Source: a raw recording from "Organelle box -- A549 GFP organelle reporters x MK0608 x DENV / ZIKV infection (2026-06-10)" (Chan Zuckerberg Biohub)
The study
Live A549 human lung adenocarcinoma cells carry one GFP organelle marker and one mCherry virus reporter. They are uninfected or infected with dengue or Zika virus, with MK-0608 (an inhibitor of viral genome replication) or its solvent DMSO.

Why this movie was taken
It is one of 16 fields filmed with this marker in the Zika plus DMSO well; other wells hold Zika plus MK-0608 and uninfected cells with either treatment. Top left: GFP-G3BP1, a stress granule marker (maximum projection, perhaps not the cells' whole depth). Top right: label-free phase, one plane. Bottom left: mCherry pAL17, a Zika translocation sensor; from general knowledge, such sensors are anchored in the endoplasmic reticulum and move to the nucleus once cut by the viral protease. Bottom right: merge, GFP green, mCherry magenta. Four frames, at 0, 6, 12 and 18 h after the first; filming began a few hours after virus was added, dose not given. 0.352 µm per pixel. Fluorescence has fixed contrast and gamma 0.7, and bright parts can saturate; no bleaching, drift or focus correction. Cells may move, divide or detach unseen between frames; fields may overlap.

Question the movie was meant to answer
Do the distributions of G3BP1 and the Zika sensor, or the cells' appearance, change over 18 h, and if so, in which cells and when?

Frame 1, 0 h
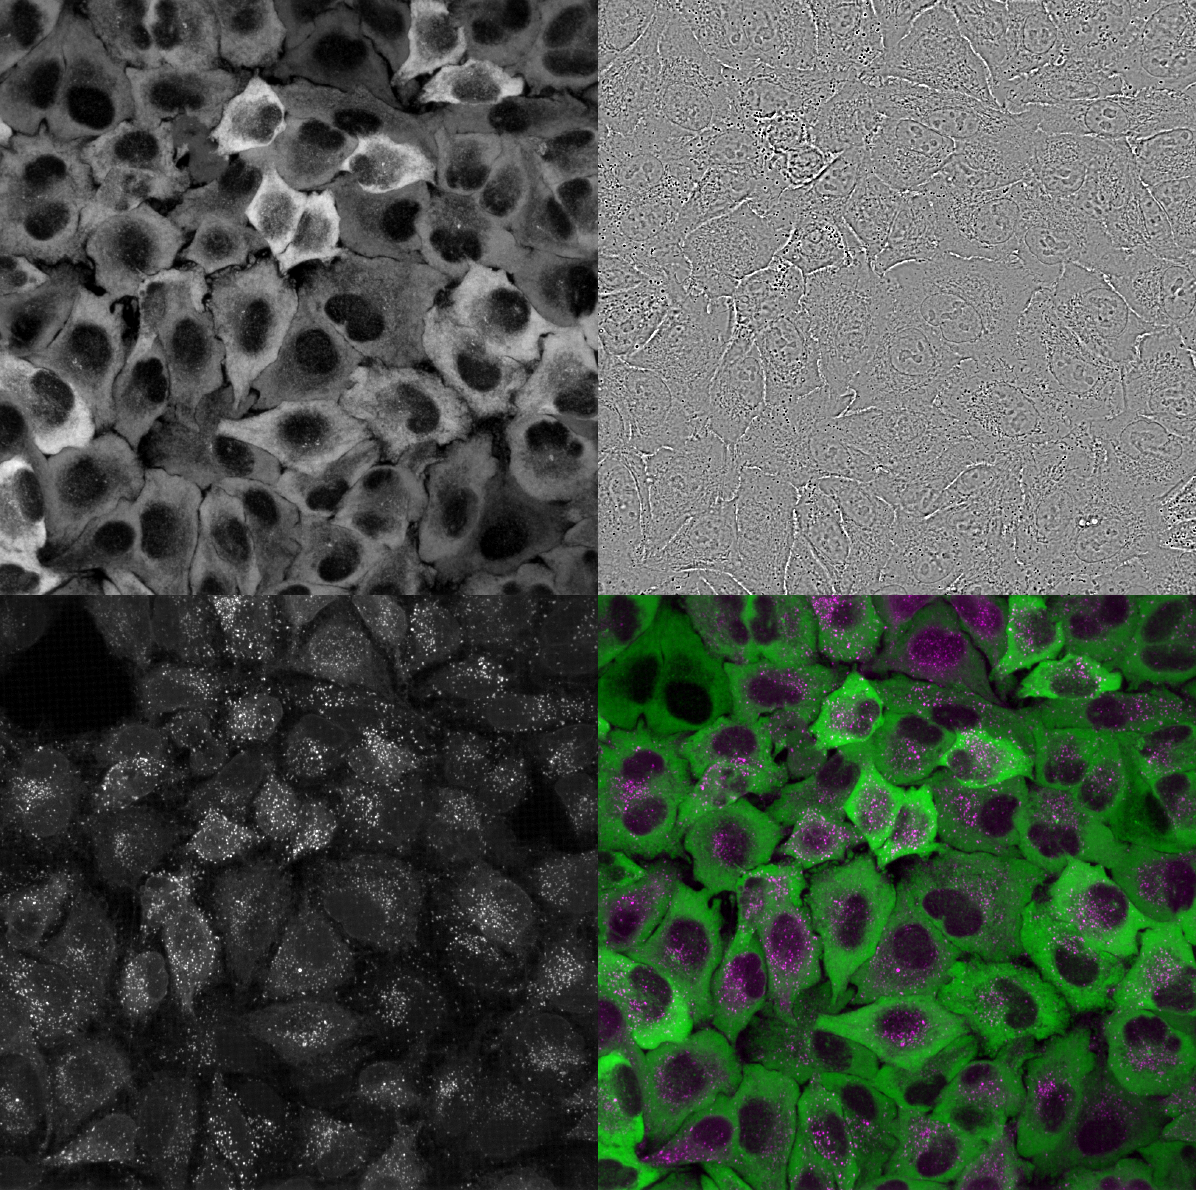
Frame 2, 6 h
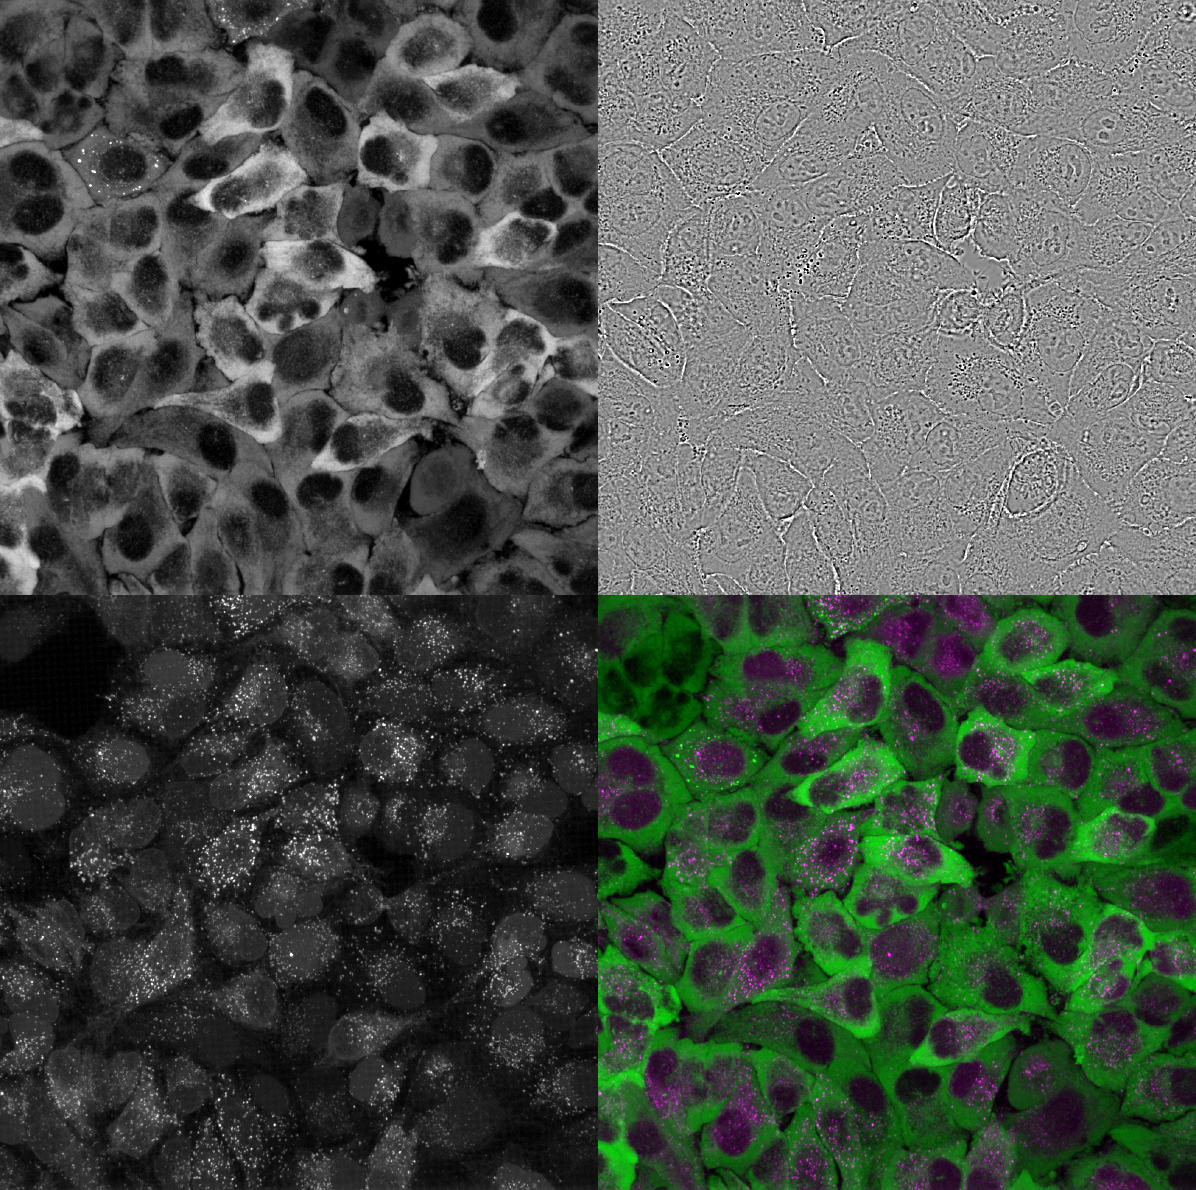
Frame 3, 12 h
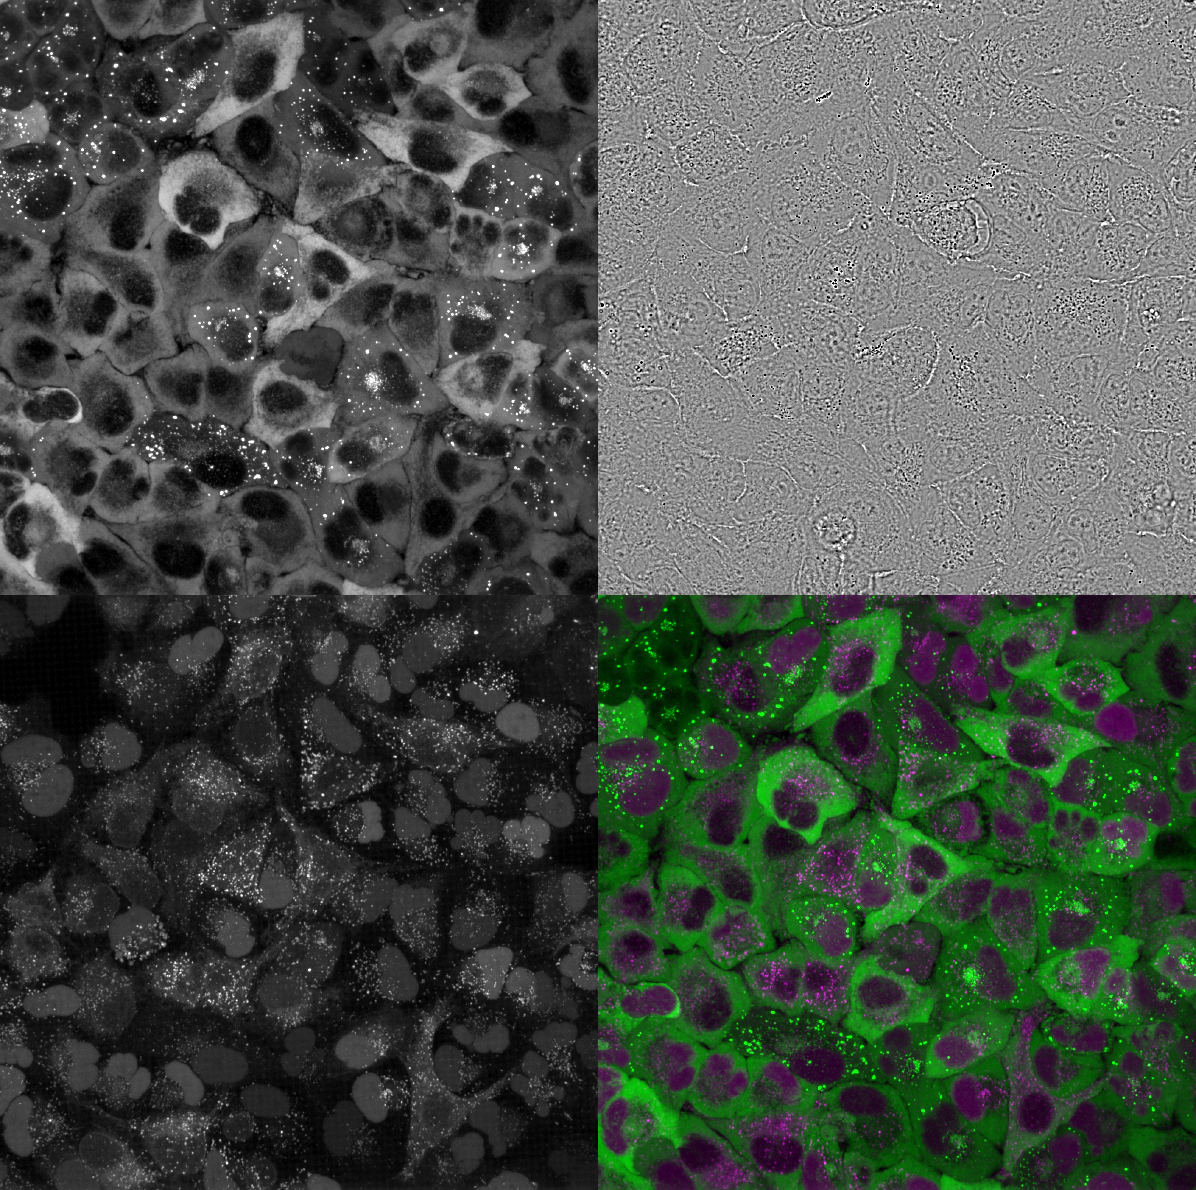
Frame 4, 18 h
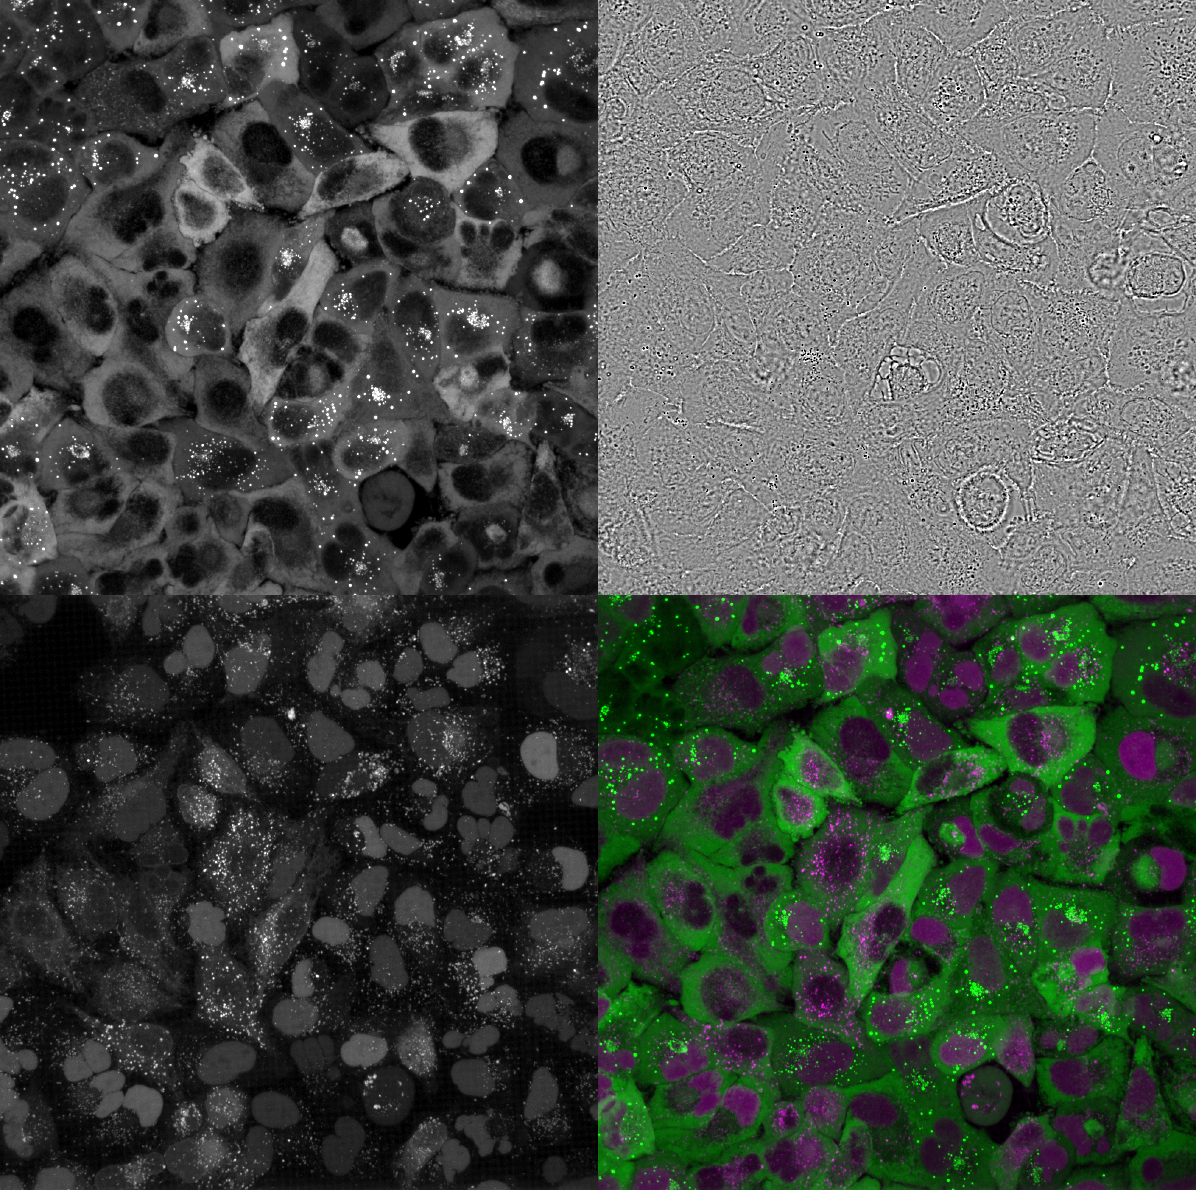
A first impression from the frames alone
Two spatial classes of G3BP1 foci, with a shift toward a compact cluster beside the nucleus. Seen: many cells hold sparse, larger round foci in the outer cytoplasm together with a tight cluster of small foci at one spot beside the nucleus. In cells probably matched by position, foci that were scattered at 12 h are more gathered beside the nucleus at 18 h, and such clusters are more conspicuous at 18 h. Known: stress granules can move along microtubules, and G3BP1 is reported to copurify with Zika replication complexes. Inference: the cluster may be a different assembly from the peripheral granules, such as G3BP1 at replication membranes, or ordinary granules transported to the centrosome. Counting 'granules' as one class would then mix a stress response with recruitment to viral membranes.

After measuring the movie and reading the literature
Zika-infected cells gather G3BP1 granules beside the nucleus
In one well of Zika-infected lung cells, some cells with G3BP1 (stress granule marker) foci have a dense knot of them beside the nucleus, in 35 of 107 measured cell regions at 12 h and 59 of 102 at 18 h, but the images do not show that the knot is a different kind of structure from the scattered foci.

No viral, granule-type or microtubule marker was imaged, so what the knot is cannot be decided here. Two parts of the first reader's claim fail or stay open: smaller foci in the knot, and a shift within individual cells.

What is seen: in this Zika+DMSO field, diffuse GFP-G3BP1 at 0-6 h gives way at 12-18 h to cells with bright foci, many with a compact knot beside the nucleus as well as scattered foci. With foci reshuffled inside approximate cytoplasm regions, 8/27 regions at 12 h and 19/30 at 18 h were more concentrated than chance. Over four fields of this one well the counts were 35/107 and 59/102. Core centres were closer to a nucleus than surrounding cytoplasm in 77/94. The uninfected field opened had no dense cores; the MK-0608 field had 2/10 regions clustered, too few for a drug claim.

What speaks against it: a stricter null found only a weak excess. The uniform-area null ignores cell thickness, so the maximum projection may account for part of the knot, and pixel merging and saturation blur focus size. In position-matched regions clustering rose in 22/34, significantly in one field of four. Of 18 h regions without a matched granule region at 12 h, 31/63 were already clustered, so slow gathering is not required, although cell movement can break matches. Size measurements are mixed: most show no difference; a few 12 h values suggest smaller or dimmer inner foci; eye-picked cells show brighter ones.

Best explanation (inference, about 60%): one granule population crowded into the juxtanuclear zone. Stress granules coalesce there along microtubules, and Zika gathers its replication vesicles at the microtubule-organising centre in A549. RNase L bodies could be the identity of all the foci.

Recruitment to viral membranes is not excluded (about 20%). Some granule-poor cells have a smooth juxtanuclear G3BP1 mass, and in a few cells foci stud the rim of a compartment; in Huh7, G3BP1 colocalises with Zika dsRNA. But most knots have no raised diffuse G3BP1 beneath them, some cells with smooth masses look rounded, and the masses could not be counted reliably.

The nearest paper opened, PMC10830107, saw canonical granules in fixed Zika-infected A549 RNase L-knockout cells and no G3BP1 enrichment in replication organelles. The record has no paper. What remains new is only the live description of knot plus scattered foci. Needed: dsRNA/NS3, pericentrin and PABP stains, nocodazole, cycloheximide, and arsenite without virus.

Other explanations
(1) G3BP1 recruited to a viral replication/assembly compartment, distinct from outer granules: about 20%. For: some granule-poor C6 cells show a smooth round juxtanuclear GFP-G3BP1 mass, and a few knots ring or sit on one; strong G3BP1-dsRNA colocalisation in Huh7 (PMC6613768). Against: no raised diffuse G3BP1 under most knots; PMC10830107 reports no enrichment in A549 replication organelles. Untested: dsRNA, NS3 or E stain.
(2) Two known granule classes (RNase L bodies with stress granules, or P-body-docked foci): about 8%. For: RNase L bodies are small and round (PMC7008361). Against: reported generally mutually exclusive with stress granules; no class difference measured. RNase L bodies as the identity of ALL foci remain plausible. Untested: PABP, DCP1, RNase L.
(3) Geometry alone (thickness in a maximum projection, merging, saturation): about 12%. For: weak result against the stricter null. Against: compact one-sided cores and rings.
(4) Aggresome-like aggregation or dying cells: explains perhaps some smooth masses (rounded outlines in phase); less likely for knots in flat cells.

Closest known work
Nearest: PMC10830107 (opened passages). Same: A549 (RNase L-knockout), Zika, G3BP1 granules (10% of cells at 24 h), their relation to viral RNA. Differs: fixed cells; passages read make no knot/outer comparison. Left as new: only the live, repeated description of a juxtanuclear knot together with scattered foci.
PMC6613768 (opened passages): Huh7; G3BP1 strongly colocalises with dsRNA and copurifies with replication complexes. Fixed; no two-arrangement count in passages read.
PMC13288479 (opened passages): Zika/WNV replication vesicles cluster at the MTOC in A549. The Fig. 2J caption (G3BP1, dsRNA, NS3 in WNV-infected A549) suggests it may show granules relative to replication sites; image not available.
PMC10754076 (opened passages): live Zika replication compartments converge beside the nucleus, nocodazole-insensitive; no G3BP passage returned.
PMC3216988 (opened passages): stress granules coalesce perinuclearly along microtubules; no virus.
PMC7008361 (opened passages): RNase L bodies are small round G3BP1 foci distinct from stress granules.

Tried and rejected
Spot counts did not separate infected from uninfected because cytoplasmic texture was counted; higher thresholds did. Core-annulus density ratios of 6-8 are not used: cores were chosen as maxima and the annulus includes neighbours; eye-picked cells gave 3.1-4.1, also selected for being clustered. The stricter null was largely negative and is reported as evidence against. Signal assigned per focus was larger inside in nearly all cells, but merging and best-disc selection bias it. The smooth-mass detector failed: 110-162 hits per frame over the C6 frames at 0-18 h taken together with their range (109-162), 116-129 in MK-0608 and 104-134 in uninfected frames. By eye, round smooth masses among its 60 top tiles came from C6 only; an impression, not a count.

